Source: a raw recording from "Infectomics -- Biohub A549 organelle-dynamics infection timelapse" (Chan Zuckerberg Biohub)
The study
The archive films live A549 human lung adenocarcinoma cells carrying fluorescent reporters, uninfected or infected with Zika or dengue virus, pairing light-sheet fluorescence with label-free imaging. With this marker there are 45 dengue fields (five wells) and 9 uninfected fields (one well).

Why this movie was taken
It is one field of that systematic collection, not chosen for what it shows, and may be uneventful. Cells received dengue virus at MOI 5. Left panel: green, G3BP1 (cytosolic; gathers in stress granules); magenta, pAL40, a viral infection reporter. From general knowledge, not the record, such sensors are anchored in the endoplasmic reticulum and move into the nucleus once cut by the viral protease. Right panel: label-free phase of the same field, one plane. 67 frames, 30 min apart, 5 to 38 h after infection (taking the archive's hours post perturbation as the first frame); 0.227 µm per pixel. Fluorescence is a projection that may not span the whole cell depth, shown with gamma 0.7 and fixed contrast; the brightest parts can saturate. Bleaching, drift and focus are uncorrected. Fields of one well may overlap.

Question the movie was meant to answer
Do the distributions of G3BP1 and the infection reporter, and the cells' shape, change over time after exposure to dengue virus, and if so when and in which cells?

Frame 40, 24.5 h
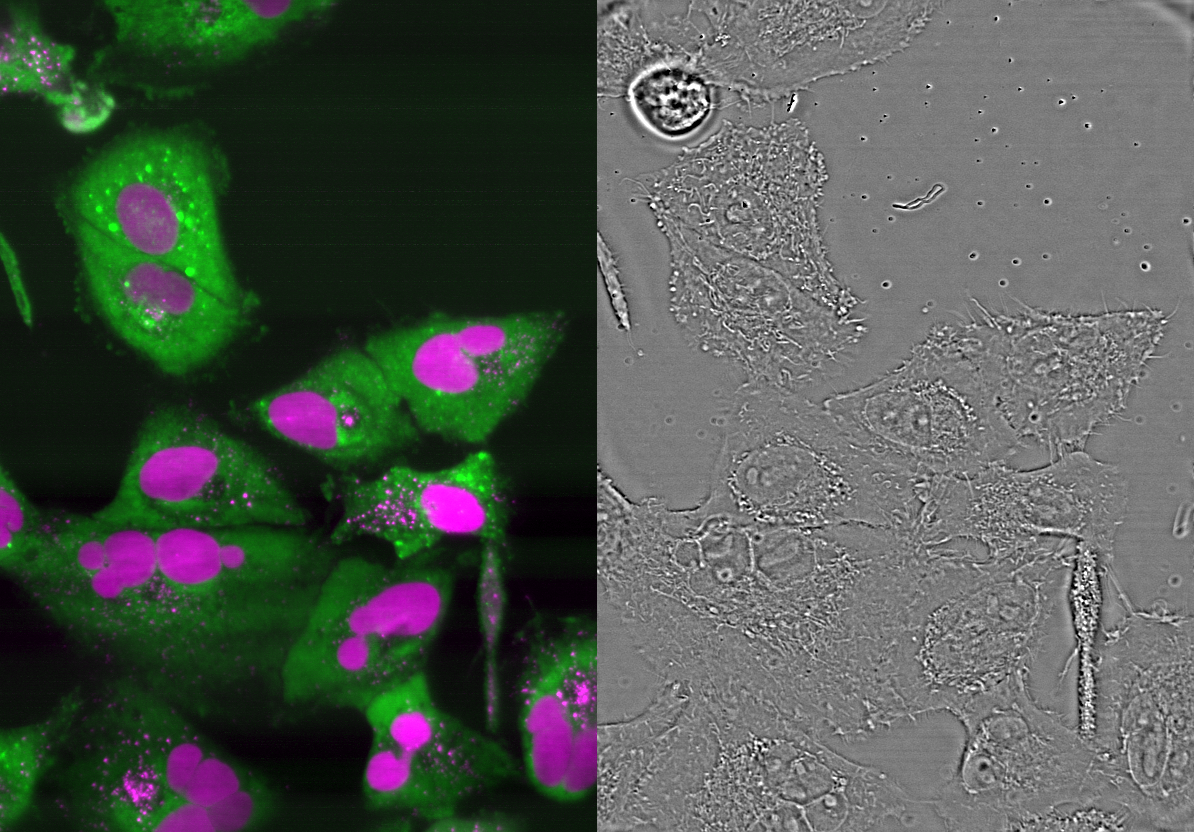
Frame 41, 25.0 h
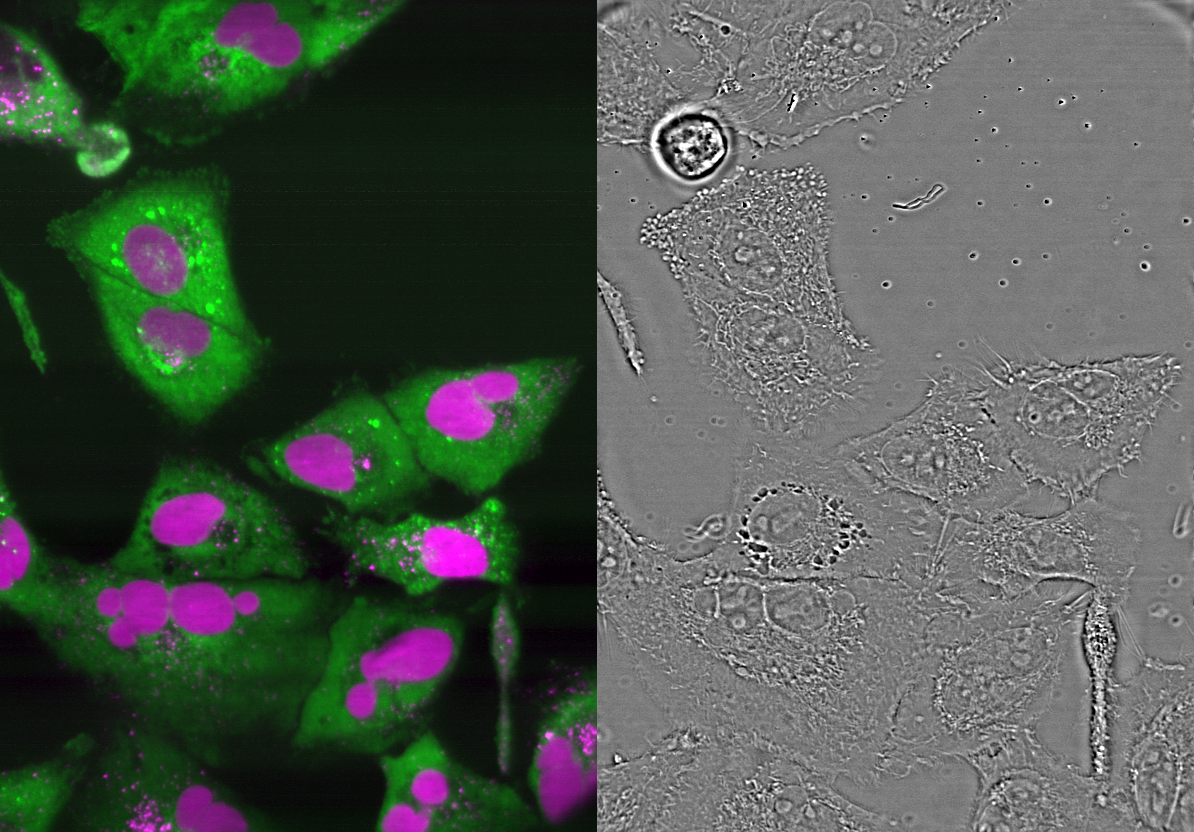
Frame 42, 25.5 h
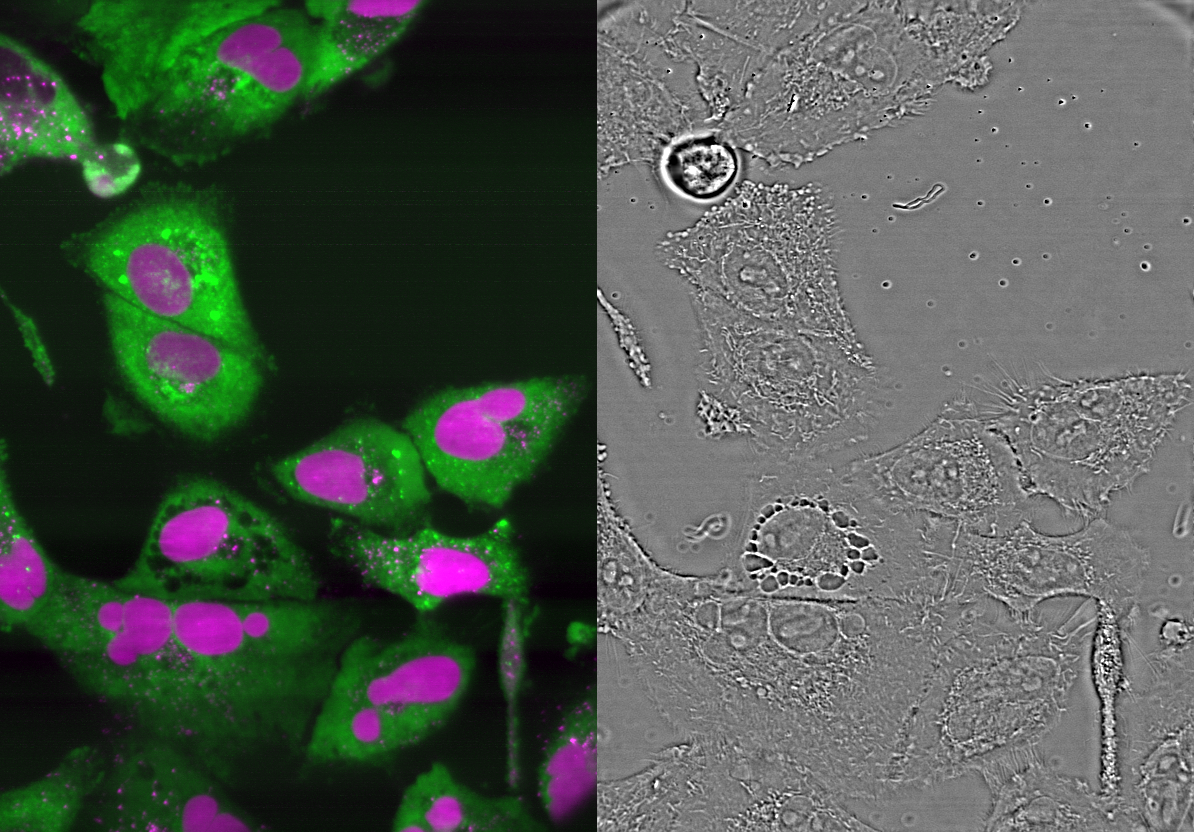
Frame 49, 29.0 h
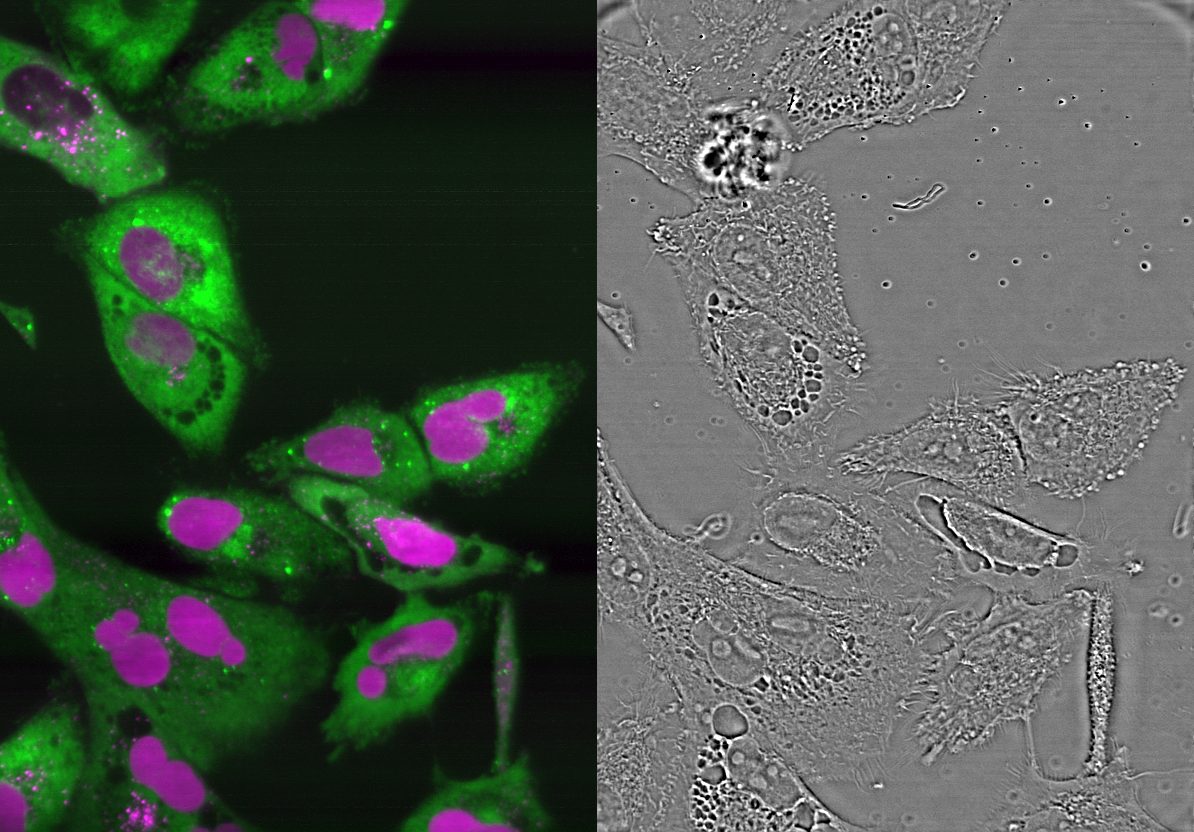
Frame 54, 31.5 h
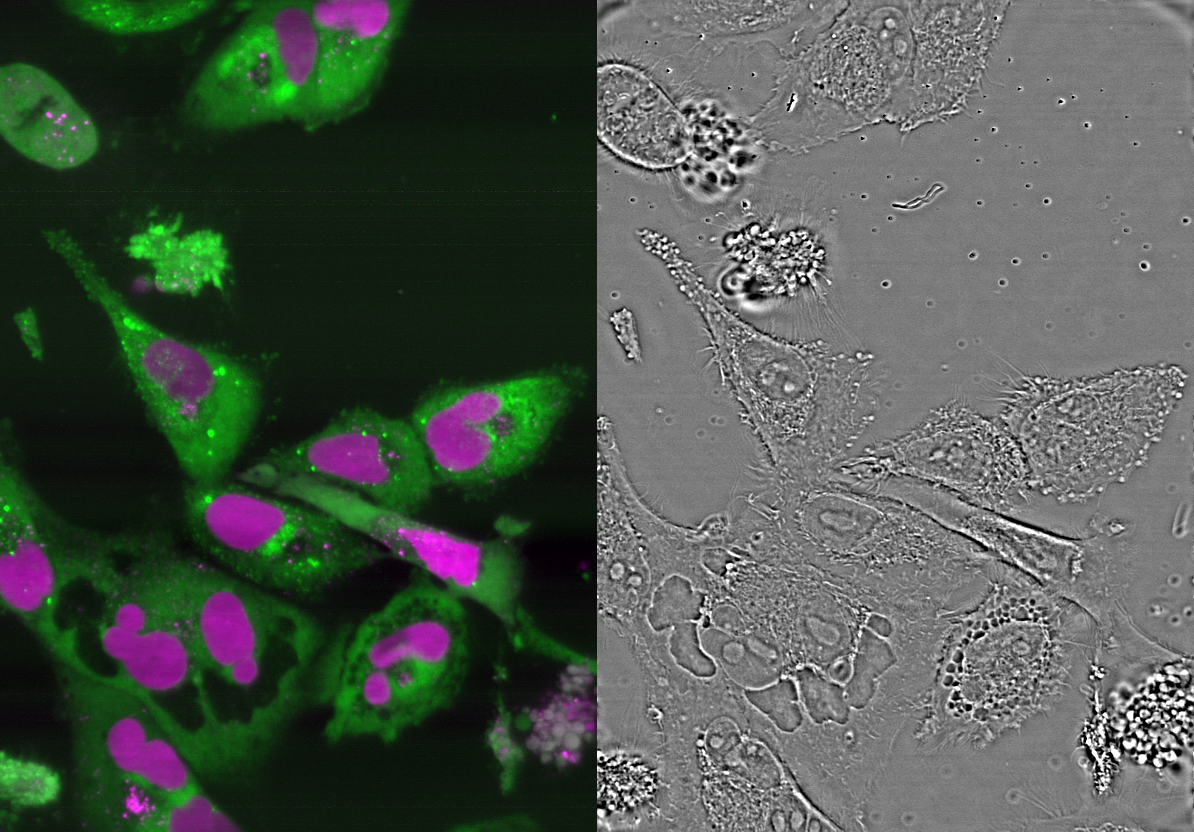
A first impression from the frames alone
G3BP1 condenses soon after the vacuoles collapse in three cells. In the first sister vacuoles are gone by 24.5 h and G3BP1 bodies appear at 25 h. In the second, most collapse by about 28 h as G3BP1 bodies and a perinuclear mass appear. In the bright pair's lower partner vacuoles vanish by 30 h and bodies are discrete by 30.5 h. Other work reports that stress granules form at and help stabilise damaged endolysosomal membranes, so collapse could be partly rupture of endolysosomes that triggers condensation (guess). A sudden return of water to the cytosol or a shared upstream stress could also do it. Exceptions weaken it: the strongly positive daughter collapses its vacuoles with smooth G3BP1, and the giant cell forms granules during foaming and again more than three hours after its chambers vanish.

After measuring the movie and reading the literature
Stress-granule protein clumps near vacuole collapse
In about half (9 of 18) of the tracked dengue-exposed lung cells that filled with large clear vacuoles and lost them again, bright clumps of the stress-granule protein G3BP1 appeared within about an hour and a half of the loss, three of them slightly before it was complete.

Two tests that the claim needs are missing: individually tracked cells that never vacuolate, and collapse scored blind to G3BP1. Rupture cannot be tested here, since no galectin, lysosome, ER or eIF2alpha marker was filmed.

What is seen: cells exposed to dengue virus go through a reversible episode in which clear vacuoles ring the nucleus, swell or merge for one to several hours, then vanish while the cell stays spread. G3BP1 bodies appear close to that moment in all three named cells. In the lower partner spots go from 0-3 to 12, 18 and 22 after the last vacuole; in the first sister from 0-3 to 18; in the second sister bodies begin one frame before the last vacuoles go. The giant cell is a true exception: bodies as foam starts, none for 3.5 h after its chambers vanish, then a burst.

Across 18 tracked vacuolating cells in five dengue fields, 9 show a clean rise near collapse, 6 of them at or after it and 3 before it is complete. Two are contaminated by neighbours, 2 rise only at other times and 5 never pass the threshold. Aligned to collapse, mean spots go from 4-5 before to about 10 one hour after. The step exceeds random times in the same cells (3.78 against 1.55, p=0.015; detrended p=0.018; other wells alone p=0.015) and peaks at collapse plus one frame. Against this, p is 0.094 without the three discovery cells and 0.054 without collapses up to frame 42. One-frame jitter moves p between 0.006 and 0.22, and four steps are negative. Subsets were not corrected for multiple testing.

A field jump at frames 40-42 in every movie raises apparent spots even in uninfected cells, and one discovery event sits on it. The projection may also hide granules pushed aside by vacuoles, which 3D data would settle.

So there is a loose temporal association; cause is open. Early bodies, silent collapses and bodies in cells without vacuoles favour a shared late stress over a strict rupture trigger. The nearest opened work shows G3BP1 granules at damaged endolysosomes in macrophages (PMC10686833). Flavivirus vacuolation (PMC7508361) and sporadic granules in dengue infection (cited in PMC5225315) are each known. I found nothing in print joining the end of vacuolation to G3BP1 condensation, within a search limited to open papers. The one uninfected field opened shows no foaming. The decisive test is faster 3D imaging of G3BP1 with galectin-3 and LAMP1 or ER markers, and collapse scored blind across all 45 dengue fields with non-vacuolating controls.

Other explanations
1. Chance overlap of two late-infection trends, plus unblinded scoring (about 25%). For: spots rise over time in dengue fields, 9 of 18 cells do not give a clean case, new-cell p is 0.094. Against: within-cell shuffled and detrended tests give p 0.015-0.018 in the full set and the other wells, with the peak at +1 frame.
2. Rupture of endolysosomal vacuoles triggers condensation (about 12%). For: abrupt loss; in first sister, lower partner and B3_T1 bodies lie in peripheral cytoplasm that had held vacuoles (by eye); endolysosomal damage gives G3BP1 granules, maximal at 20 min (PMC10686833). Against: bodies start before complete collapse in 3 of 9 cases and at other times in giant and B3_R; 5 of 18 collapses give none; vacuole identity unknown; no galectin or LAMP; granules may simply occupy whatever cytosol lies outside the perinuclear organelle mass.
3. Sudden change in cytosol volume, ions or crowding as vacuole fluid leaves (about 5%). Returning water would dilute and tend to oppose crowding-driven condensation; no volume measurement.
4. Optical or projection artefact (about 3% for the whole effect). The projection may not span the cell depth, so vacuoles could displace granules out of the range shown and collapse could bring them back; the frame 40-42 jump changes sharpness. Against: bright bodies persist for hours and cases at frames 45-56 lie outside the jump. This cannot be fully excluded without the 3D data.

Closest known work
Nearest: PMC10686833 (opened passages; Bussi 2023). G3BP1 granules form at LLOMe-, silica- or M. tuberculosis-damaged endolysosomes in macrophages, maximal at 20 min, with eIF2alpha phosphorylation. Same: G3BP1 condensation tied to loss of compartment integrity. Differs: damage proven by galectin-3, small endolysosomes, no dengue; at 1 s resolution G3BP1 precedes galectin-3. Left as new: only the timing of G3BP1 bodies near the end of vacuolation in dengue-exposed cells, 9 of 18.
PMC5225315 (opened passages; Roth 2017): no granules in dengue-infected Huh7 by eIF3B, while citing a few sporadically oscillating granules (Ruggieri 2012, not opened). Same: sporadic granules. Differs: Huh7, fixed staining; a text search for 'vacuol' returned no passage.
PMC7508361 (opened passages): Zika gives paraptosis-like vacuolization in myoblasts, citing Monel 2017 (not opened). Differs: Zika, fixed cells; no 'stress granule' passage returned and no reversal in the passages read.
PMC6613768 (abstract only): Zika blocks arsenite-induced granules.

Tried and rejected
A loose spot detector marked cell edges and the honeycomb between vacuoles and was replaced by a curvature-isotropy detector. That finds the visible bodies but still gives false spots on vacuole walls, in nuclei and on neighbours. A first run of it returned nothing. Automatic nuclear segmentation was dropped because multinucleate and dead cells broke it. The position of bodies relative to old vacuoles was judged only by eye. A last search was refused, limit reached. Not run: individually tracked non-vacuolating controls, blinded collapse scoring, the other eight uninfected fields.

